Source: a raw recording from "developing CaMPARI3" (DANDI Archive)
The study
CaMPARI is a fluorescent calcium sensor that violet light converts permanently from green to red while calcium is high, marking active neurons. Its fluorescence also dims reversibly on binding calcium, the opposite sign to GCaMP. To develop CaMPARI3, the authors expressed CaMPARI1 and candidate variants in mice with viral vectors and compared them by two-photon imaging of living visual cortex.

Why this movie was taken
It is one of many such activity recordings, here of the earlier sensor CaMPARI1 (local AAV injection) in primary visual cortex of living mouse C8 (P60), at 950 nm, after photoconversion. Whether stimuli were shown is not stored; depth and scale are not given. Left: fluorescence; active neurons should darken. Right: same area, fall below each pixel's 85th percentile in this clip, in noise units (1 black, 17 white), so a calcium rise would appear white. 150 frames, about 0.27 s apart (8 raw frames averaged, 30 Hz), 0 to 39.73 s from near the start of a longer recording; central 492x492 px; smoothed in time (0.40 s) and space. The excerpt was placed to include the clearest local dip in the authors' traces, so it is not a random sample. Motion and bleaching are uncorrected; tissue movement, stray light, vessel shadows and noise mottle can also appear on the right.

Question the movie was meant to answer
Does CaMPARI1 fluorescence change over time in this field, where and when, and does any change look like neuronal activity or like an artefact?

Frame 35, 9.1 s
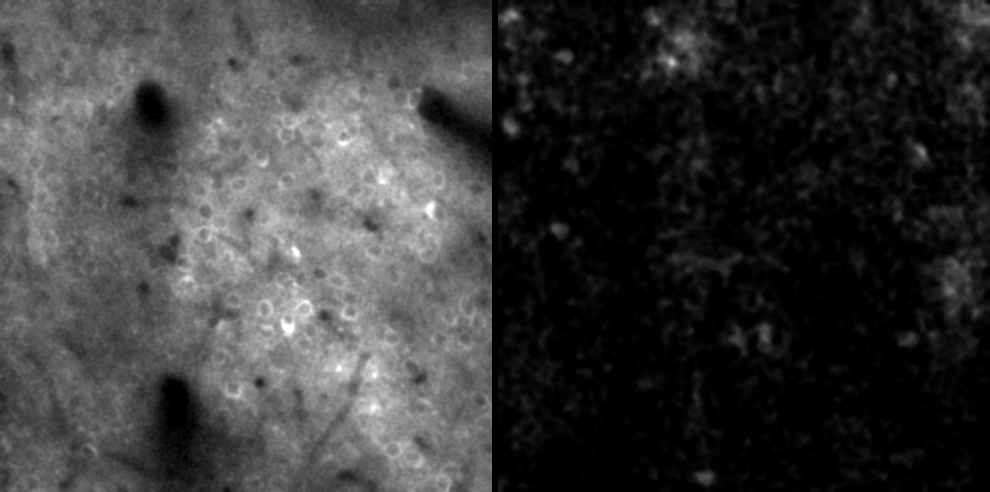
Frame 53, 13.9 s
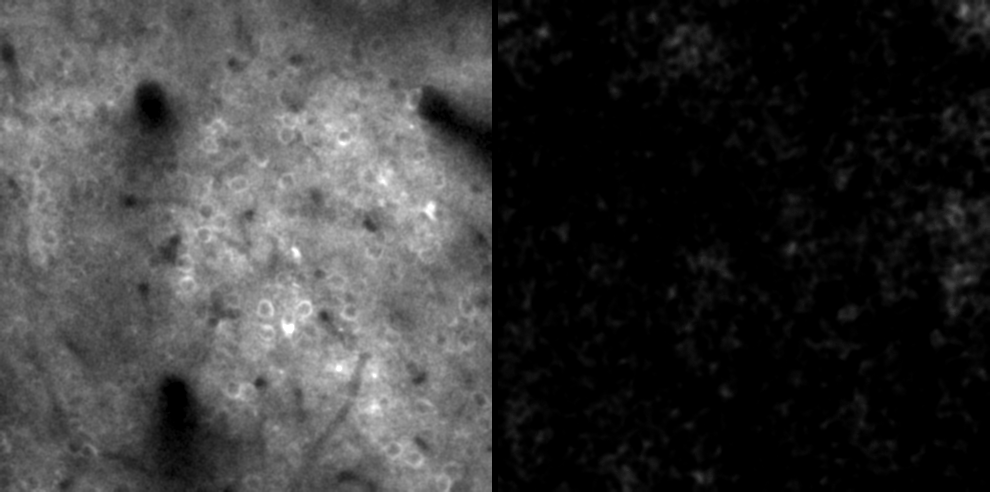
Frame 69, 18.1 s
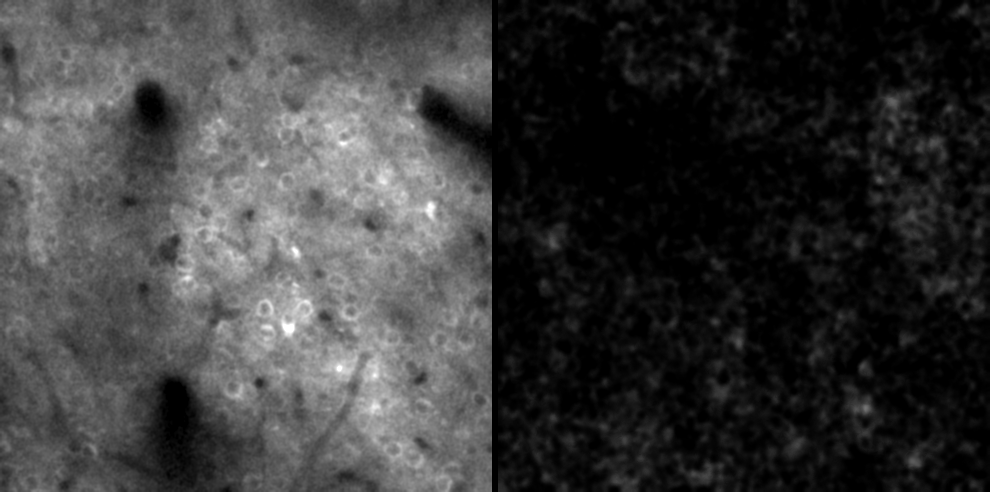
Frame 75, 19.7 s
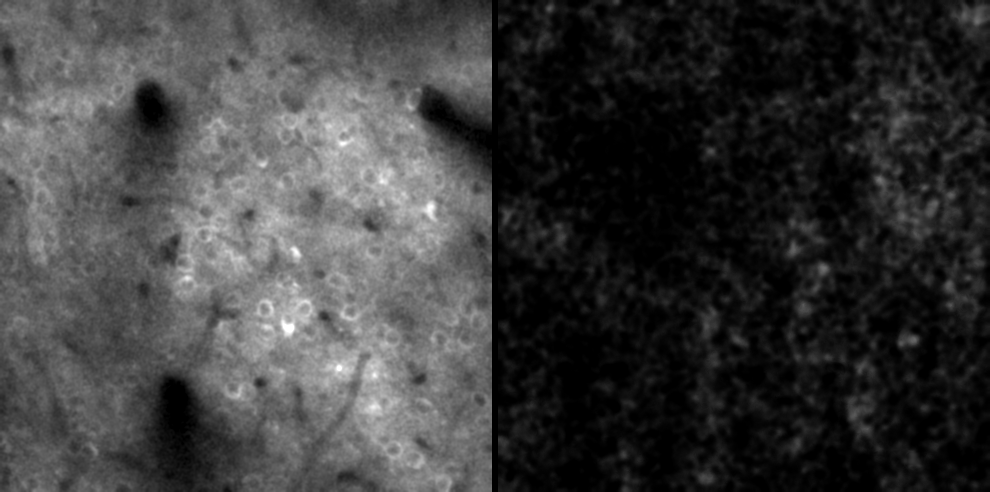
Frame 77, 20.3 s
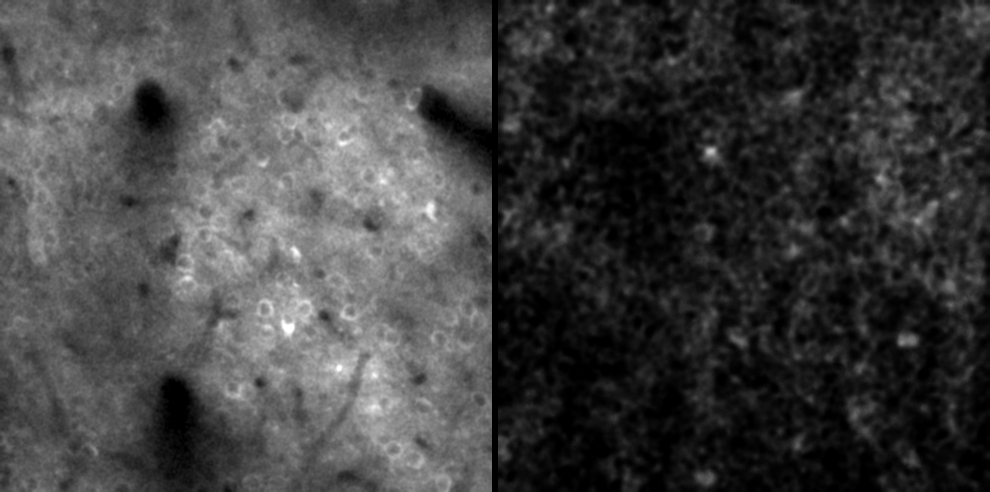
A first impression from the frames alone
Field-wide dimming recurs about every 12 s, with a time course that would fit an 8 s blank followed by a 4 s stimulus. Diffuse dimming starts near 8.5, 20 and 32 s, reaches about 2, 4 and 4%, and lifts near 12-13, 24.5 and 36-37 s. The notes cite 4 s gratings and 8 s blanks in earlier work on this sensor family. A clip starting near the onset of an 8 s blank would put stimuli at roughly 8-12, 20-24 and 32-36 s, matching both starts and ends. That would make this a visually driven recording with an unstored stimulus clock. Whether the source is neuropil calcium, blood absorption or brightness stays open. Stimulus timing is inference, and the first fall is only half the later ones.

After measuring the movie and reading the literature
Hidden 12-second stimulus clock in visual cortex recordings
All six recordings examined dim by a few percent at the same point of a twelve-second cycle counted from the start of recording, so the mice were very probably shown a repeating visual stimulus whose timing the files do not store.

The question was whether a field-wide dimming, repeating about every 12 s, betrays an unstored visual stimulus. Very probably it does. No stimulus log, stimulus-free clip or calcium-insensitive channel was available, so the final controls could not be run.

In the main clip the whole field darkens three times, by 2.1, 4.0 and 4.1%, without lateral movement above 0.05 px. Three cycles are weak evidence, the first is half size, and a smaller step falls off the cycle. But the idea makes a strict prediction: if acquisition begins with an 8 s blank, every recording should be dimmest 8-12 s into each 12 s cycle counted from raw frame zero, wherever it was cut. In 6 of 6 clips the fitted minimum lies at phase 10.8-11.6 s, although the excerpts start at scattered phases. The joint period is 12.01-12.02 s; the five held-out clips reach R2 0.74, above all 3,000 random-offset draws; 19 of 19 scorable cycles dim. The clip labelled as visual stimulation shares the phase.

A laser fluctuation locked to acquisition start is the main technical rival. The drop does scale with brightness in 5 of 5 CaMPARI1 clips, and after brightness is regressed out the drop map repeats clearly only in the two C8 fields. What speaks against it is cells: after local background is subtracted, 99 of 156 soma-sized dimming events fall at the same phase against 47 expected, whereas brightening events show no preference. Fifty-seven events do fall elsewhere, and the test passes alone in only 3 of 5 clips. Of 51 dimming somata, 40 appear in a single cycle, as direction-tuned cells might.

The pixels fix the period better than the split: stimuli of 3, 4 or 5 s fit almost equally. The 4 s stimulus and 8 s blank rest on print, where that timing is given for CaMPARI2 in V1 at 30 Hz and 950 nm and 4 s gratings with 4 or 8 s of grey for CaMPARI1. That gratings were shown is inferred.

What dims between the somata is untested. The fall is half complete by 1 s and equal near and far from visible vessels, favouring neuropil calcium, which responds reliably to gratings in V1. Yet gratings also dim GFP, which does not sense calcium, and my vessel measurement could not have excluded a 1 px dilation. For a negative sensor, blood absorption has the same sign as calcium.

No source paper was found. This is an ordinary visual response under a known protocol. Its value is practical: the stimulus phase of these six recordings can be recovered, and they should not be read as spontaneous activity.

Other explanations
1) Chance or spontaneous slow rhythm: 0.01. For: three cycles per clip, first one half size, off-cycle dips exist. Against: phase shared by 6 of 6 clips. 2) Laser or detector fluctuation tied to acquisition start, with no stimulus: 0.04. For: in 5 of 5 CaMPARI1 clips the drop scales with brightness (r -0.95 to -0.998), as laser power would give; and once brightness is regressed out, the residual drop map repeats between cycles clearly only in the two C8 fields (r 0.48-0.85) and weakly elsewhere (0.02-0.45). Against: pooled soma events after local subtraction keep the phase, and C8 block drops range from -0.3 to -7.8% in one cycle. 3) Additive screen light as cause of the dimming: below 0.01; the drop is proportional to brightness. 4) Focus or lateral motion: 0.02. Lateral shift at most 0.1 px in CaMPARI1 clips (0.45 px in the enlarged CaMPARI3 crop); axial motion not excluded. 5) An 8 s cycle: rejected, R2 at most 0.07 in every clip. 6) Haemodynamic occlusion as main source of the diffuse part (a rival to neuropil calcium, not to the clock): 0.33. For: same sign, known for GFP. Vessel test: areas change -0.5 to +1.9%, but a synthetic dilation of 1 px per side gives only 1.5-3.4%, so that test cannot exclude small dilation.

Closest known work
Nearest: PMC6202339 (opened): CaMPARI2 in mouse V1, '4 s of drifting grating movement followed by 8 s of blank display', 30 Hz, 950 nm. Same timing as recovered here; differs in sensor, and the passages read treat neuropil as contamination to subtract (r = 0.6). PMC9871923 (opened): CaMPARI1 against CaMPARI2 in V1, 4 s gratings with 4 or 8 s grey, green decrease during stimuli in some neurons; Figure 4A caption describes example CaMPARI1 traces. Per-cell analysis; no field-wide dimming in the passages read. PMC10570384 (opened): 4 s grating then 8 s grey for photoconversion. PMC5519560 (opened): V1 neuropil responds to gratings more strongly and reliably than somata, with OGB and GCaMP6s. PMC12119086 (opened): gratings dim GFP in two-photon V1 imaging. LEFT AS NEW: only the recovered stimulus phase of these files and the size of CaMPARI1's diffuse dip.

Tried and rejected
An 8.03 s trial clock suggested by 9640 = 40 x 241 frames: rejected. Vessel area as a test of dilation: not sensitive enough, since a synthetic 1 px dilation changes area by only 1.5-3.4%. Repeatable spatial maps as an argument against a laser cause: my first version (r 0.30-0.88) partly reflected brightness and detector offset; after regression it holds in 2 of 5 fields. Stimulus duration from the pixels: 3-5 s indistinguishable. Fractional dimming inside vessels: not interpretable, because detector offset is unknown and dark values are clipped in the main clip. Soma timing in single clips: below 0.05 in 3 of 5. Responsive somata in a check were chosen by their dip, so their amplitude is biased upwards. Stimulus direction: too few cycles. EXCERPTING: clips were placed around a clear dip in the authors' traces, which favours finding a dip, but excerpt starts fall at 0.8, 10.4, 3.1, 3.0, 4.1 and 11.4 s of the cycle, so a shared phase from raw frame zero cannot come from the cut. Eight- or twelve-frame averaging and 0.40 s smoothing blur onsets but cannot create a 12 s period; display contrast is fixed within each clip, and the left panel was used, so the 85th-percentile baseline of the right panel is not involved.

